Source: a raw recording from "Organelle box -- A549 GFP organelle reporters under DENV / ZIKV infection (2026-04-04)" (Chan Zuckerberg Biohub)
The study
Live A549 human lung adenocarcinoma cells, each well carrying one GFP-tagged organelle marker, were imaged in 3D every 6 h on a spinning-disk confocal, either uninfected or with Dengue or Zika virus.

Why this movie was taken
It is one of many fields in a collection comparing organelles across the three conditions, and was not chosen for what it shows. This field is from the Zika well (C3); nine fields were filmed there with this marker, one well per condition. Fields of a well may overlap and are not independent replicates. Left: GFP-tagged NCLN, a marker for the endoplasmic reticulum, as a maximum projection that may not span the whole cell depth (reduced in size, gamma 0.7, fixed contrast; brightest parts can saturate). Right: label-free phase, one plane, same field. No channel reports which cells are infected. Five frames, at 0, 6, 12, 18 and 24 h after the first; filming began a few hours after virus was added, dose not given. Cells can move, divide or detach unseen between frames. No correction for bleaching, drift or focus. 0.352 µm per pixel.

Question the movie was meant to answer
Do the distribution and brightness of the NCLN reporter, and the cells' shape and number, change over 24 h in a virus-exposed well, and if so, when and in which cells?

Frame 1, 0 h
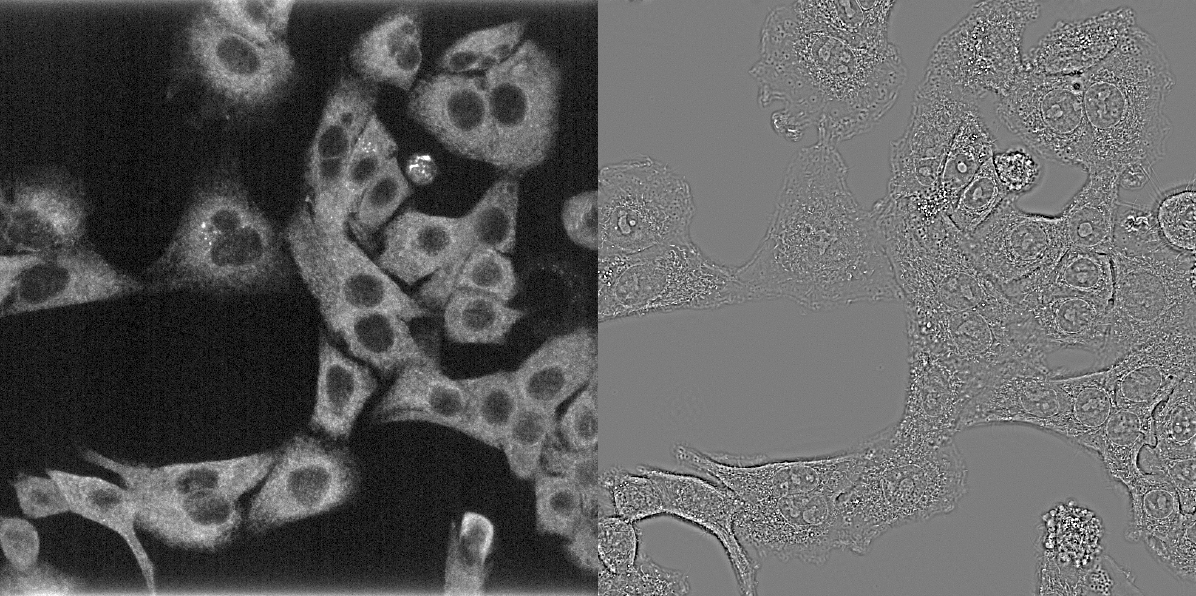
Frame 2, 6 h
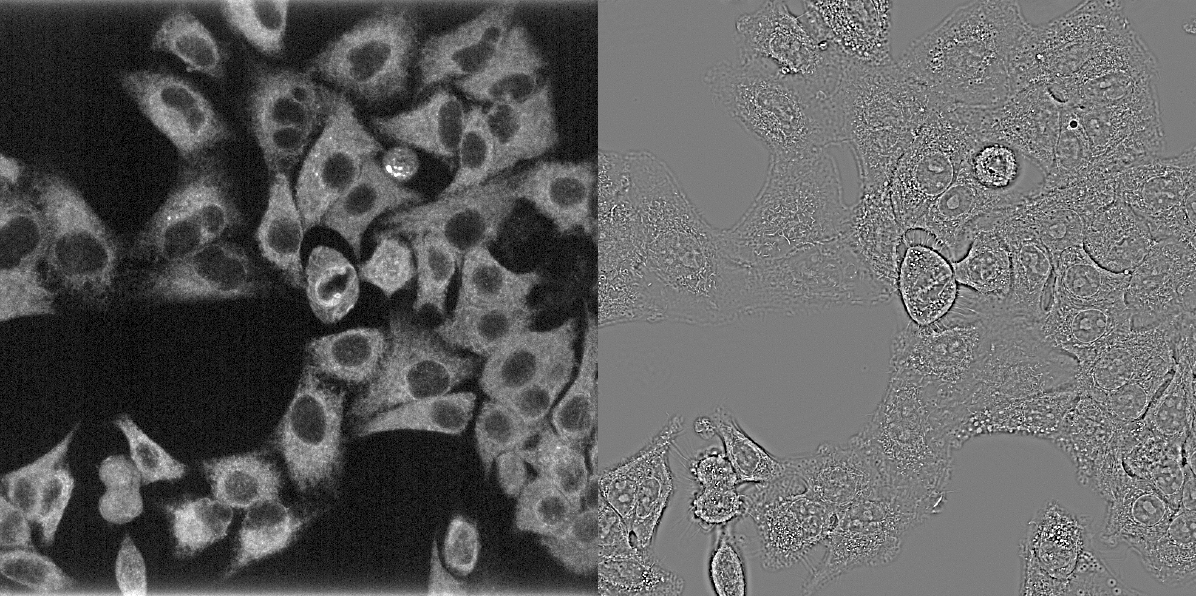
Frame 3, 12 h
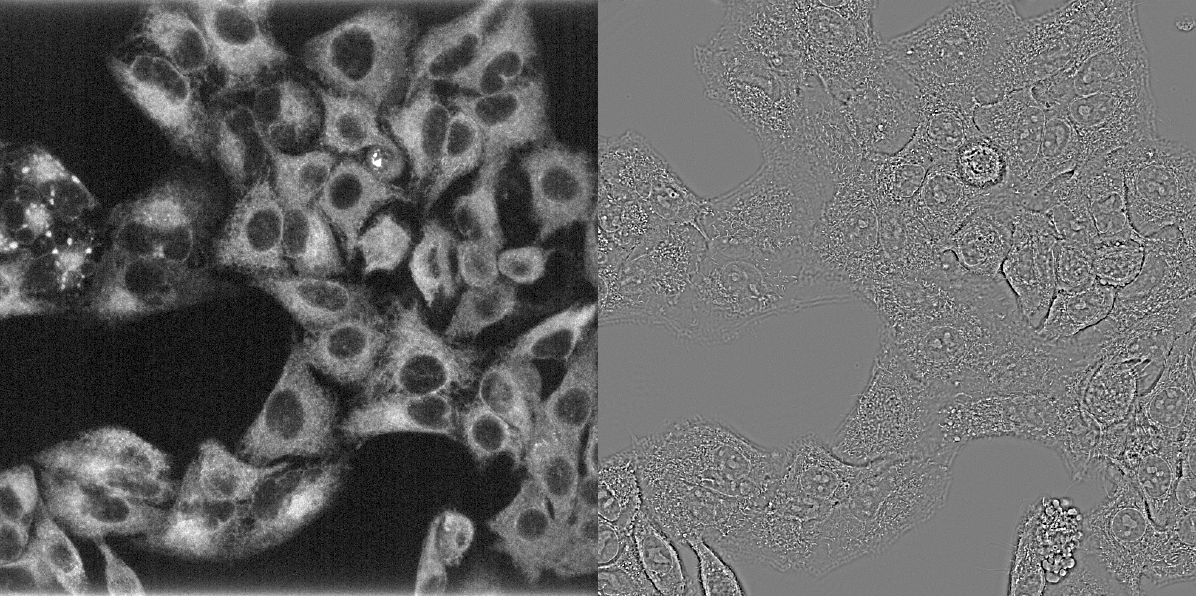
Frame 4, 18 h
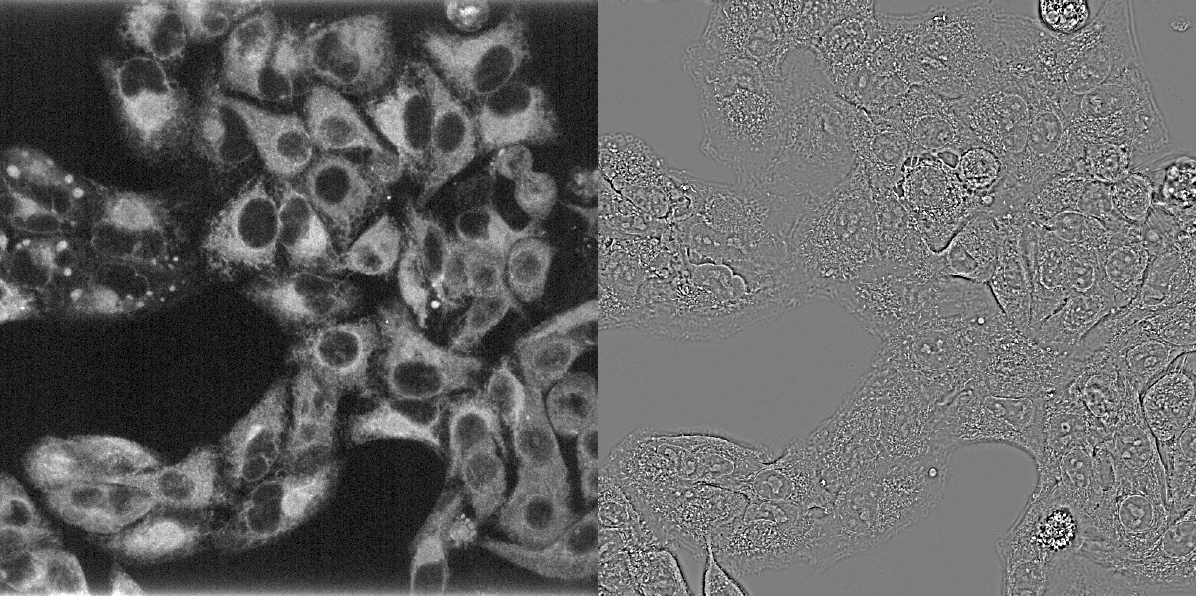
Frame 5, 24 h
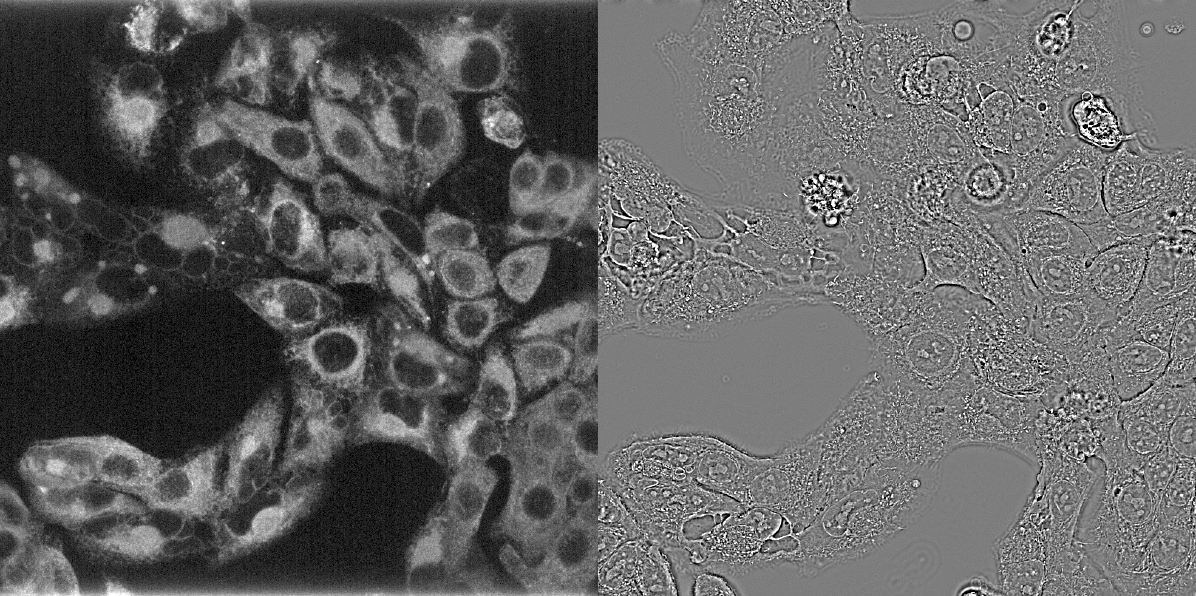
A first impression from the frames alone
Tagged ER goes from saturated clumps to smooth dispersed globules to a dim foam. Seen: at 12 h these cells hold very bright irregular NCLN clumps among dark spaces. At 18 h they hold rounder, scattered bodies. At 24 h only a few smooth, dimmer masses remain between many signal-poor compartments, and the brightest material is gone although phase still shows attached cell material. Inference: the clumps may disperse, be degraded (for example by ER-phagy) or be diluted as the cytoplasm swells, so vacuolation may come with loss of the ER reporter, not just its displacement. Typical brightness over the whole field falls only slightly (notes), so the loss looks local. Cell exchange or a change of focus between frames could mimic this sequence.

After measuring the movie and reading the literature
Tagged ER gathers into fewer, larger, dimmer bodies
In one group of lung cells in a Zika-exposed well, small bright bodies of tagged endoplasmic reticulum became larger, smoother and dimmer between 12 and 24 h while the rest of the network became sparse; ER gathering of this kind is known in Zika infection, and whether any of the tagged ER is destroyed cannot be told from these images.

What cannot be tested here comes first: no channel marks infection, frames are 6 h apart, and the GFP image is a maximum projection that may not span the cell. Cause, merging and true loss of reporter are therefore inference.

What is seen: at 0 and 6 h the left-edge cells carry ordinary diffuse ER signal. By 12 h several hold a dense mass beside the nucleus and about a dozen small, very bright bodies. By 18 h the bodies are rounder, and by 24 h a few large, smooth, dimmer ones remain among thin-rimmed dark spaces. Median width rises from 1.78 to 2.21 to 3.17 µm (12, 16, 9 bodies) and peak falls from 198 to 138 to 107. The clumps are hardly saturated (11 of 20,350 pixels), the bodies coarsen rather than disperse, and some dark spaces are nuclei.

The loss of reporter is undecided. For it: mean brightness fell in 6 of 6 dense masses and summed signal in 4 of 6, whole-cell signal in 3 of 3 cells (-9% to -34%), and the left-edge sum by 28%. Against it: summed signal rose in 2 of 6 masses, median light per body ended higher (4742, 4150, 6384) although the total over bodies ended 19% lower, and the rest of the field dimmed by 12% as well.

The projection could produce part of the dimming, since flatter or broader material lowers the maximum without any loss, and material can leave the imaged depth. Cells also cross the frame edge. It is less likely to produce the rounding: edges sharpened in 5 of 6 masses, and blurred in one.

The shapes fit known Zika biology. In HeLa cells ER clusters arise at many sites, grow, merge and converge near the nucleus while the remaining ER becomes sparse (PMC10754076). That paper, as read, does not describe dimming. A review describes ER-derived vacuoles and viral cleavage of FAM134B, which makes ER-phagy less likely (PMC6971992).

The full sequence is in 1 of 4 Zika fields. Bright bodies recur by eye in 2 of 3 others, and dense masses also in the one Dengue field, so this is not Zika-specific. They were not seen in the one uninfected field, but automatic counts did not separate wells.

Verdict: tagged ER really changes from bright small bodies to fewer, larger, dimmer ones in one group of cells, most likely a case of known flavivirus ER condensation. Degradation or dilution can be neither shown nor excluded. Summed full-depth signal per tracked cell with a viral stain would decide. The archive record reports no result.

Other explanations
For the SHAPE change (rest of the probability): reporter aggregation or general stress/dying-cell change not specific to virus, about 15%; cell exchange or movement between frames making different cells look like a series, about 10% (only 2 cells followed with fair confidence); focus or saturation artefact, under 5% (edges sharper in 5 of 6 masses; the blurrier one could be local focus or depth).
For the DIMMING, which may have several causes at once:
1. Field-wide dimming (bleaching, focus, staging, or real) contributes: rest of field -12%; fields ZIKV_2 and ZIKV_7 fell about 17% and 20% in a rough filtered measure, while uninfected_1 rose 5%. It does not cover the larger falls (-27% to -69% in 4 of 6 mass sums).
2. True local loss of reporter (degradation, ER-phagy, reduced synthesis), about 30% that it is a substantial part. For: 3 of 3 whole cells and 4 of 6 masses fell. Against: 2 of 6 masses rose; median light per body ended higher; two of the three cells fell by -9% and -23%, near the field-wide -12%; the third is cut by the frame. A review states ZIKV NS2B3 cleaves FAM134B and blocks reticulophagy (PMC6971992), which makes ER-phagy in particular less likely.
3. Spreading, flattening or swelling seen through a maximum projection, about 40% as a substantial part: thinner or broader material gives a lower maximum with no loss. For: local background around bodies falls 46, 34, 26. Against: thresholded foreground area fell 25.3k to 20.8k pixels, though empty vacuoles drop below threshold.

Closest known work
NEAREST, opened in passages: PMC10754076. ZIKV-infected HeLa cells with a live ER reporter; multisite ER clusters that grow, merge and converge to perinuclear masses of 50-300 µm² at about 16-28 hpi; other ER sparser; about 51% of ER in the main mass. Same: scattered bodies, enlargement, perinuclear masses (41-173 µm² at 24 h here), sparse remainder. Differs: A549, NCLN, 6 h steps, smooth round bodies, fall in brightness, late foam, no viral stain. What is left as new: the dimming and smooth rounding, in one field.
PMC6971992 (review, opened in passages): cites Monel 2017 for ER-derived vacuoles and paraptosis-like death, and NS2B3 cleavage of FAM134B blocking reticulophagy. Same: foam-like vacuolation. Differs: secondary account, no such image series read.
Not opened, abstracts only: PMC7708840 (dense tubular matrices in the central ER); PMC8435300 (viral factories of deranged ER); PMC9555206 and PMC7697661 (ZIKV vacuoles in neural progenitors).

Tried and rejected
- Laplacian-of-Gaussian blob count in six movies: no difference between wells; swamped by noise and texture.
- Top-hat body segmentation: missed the plainly visible bodies, failed its positive control, discarded. Its foreground means use the same phase filter and are only a rough guide.
- Local-maximum finder: finds the visible left-edge bodies but also ordinary texture; does not separate wells.
- My first version cited only the one mass whose sum was stable; the other five of a check are now reported, and the verdict on loss moved from not supported to cannot tell.
- Hand polygons and hand-picked bodies are subjective; no repeat by a second observer, no boundary-sensitivity test, no significance test.
- One uninfected and one Dengue field only (limit of five movies).

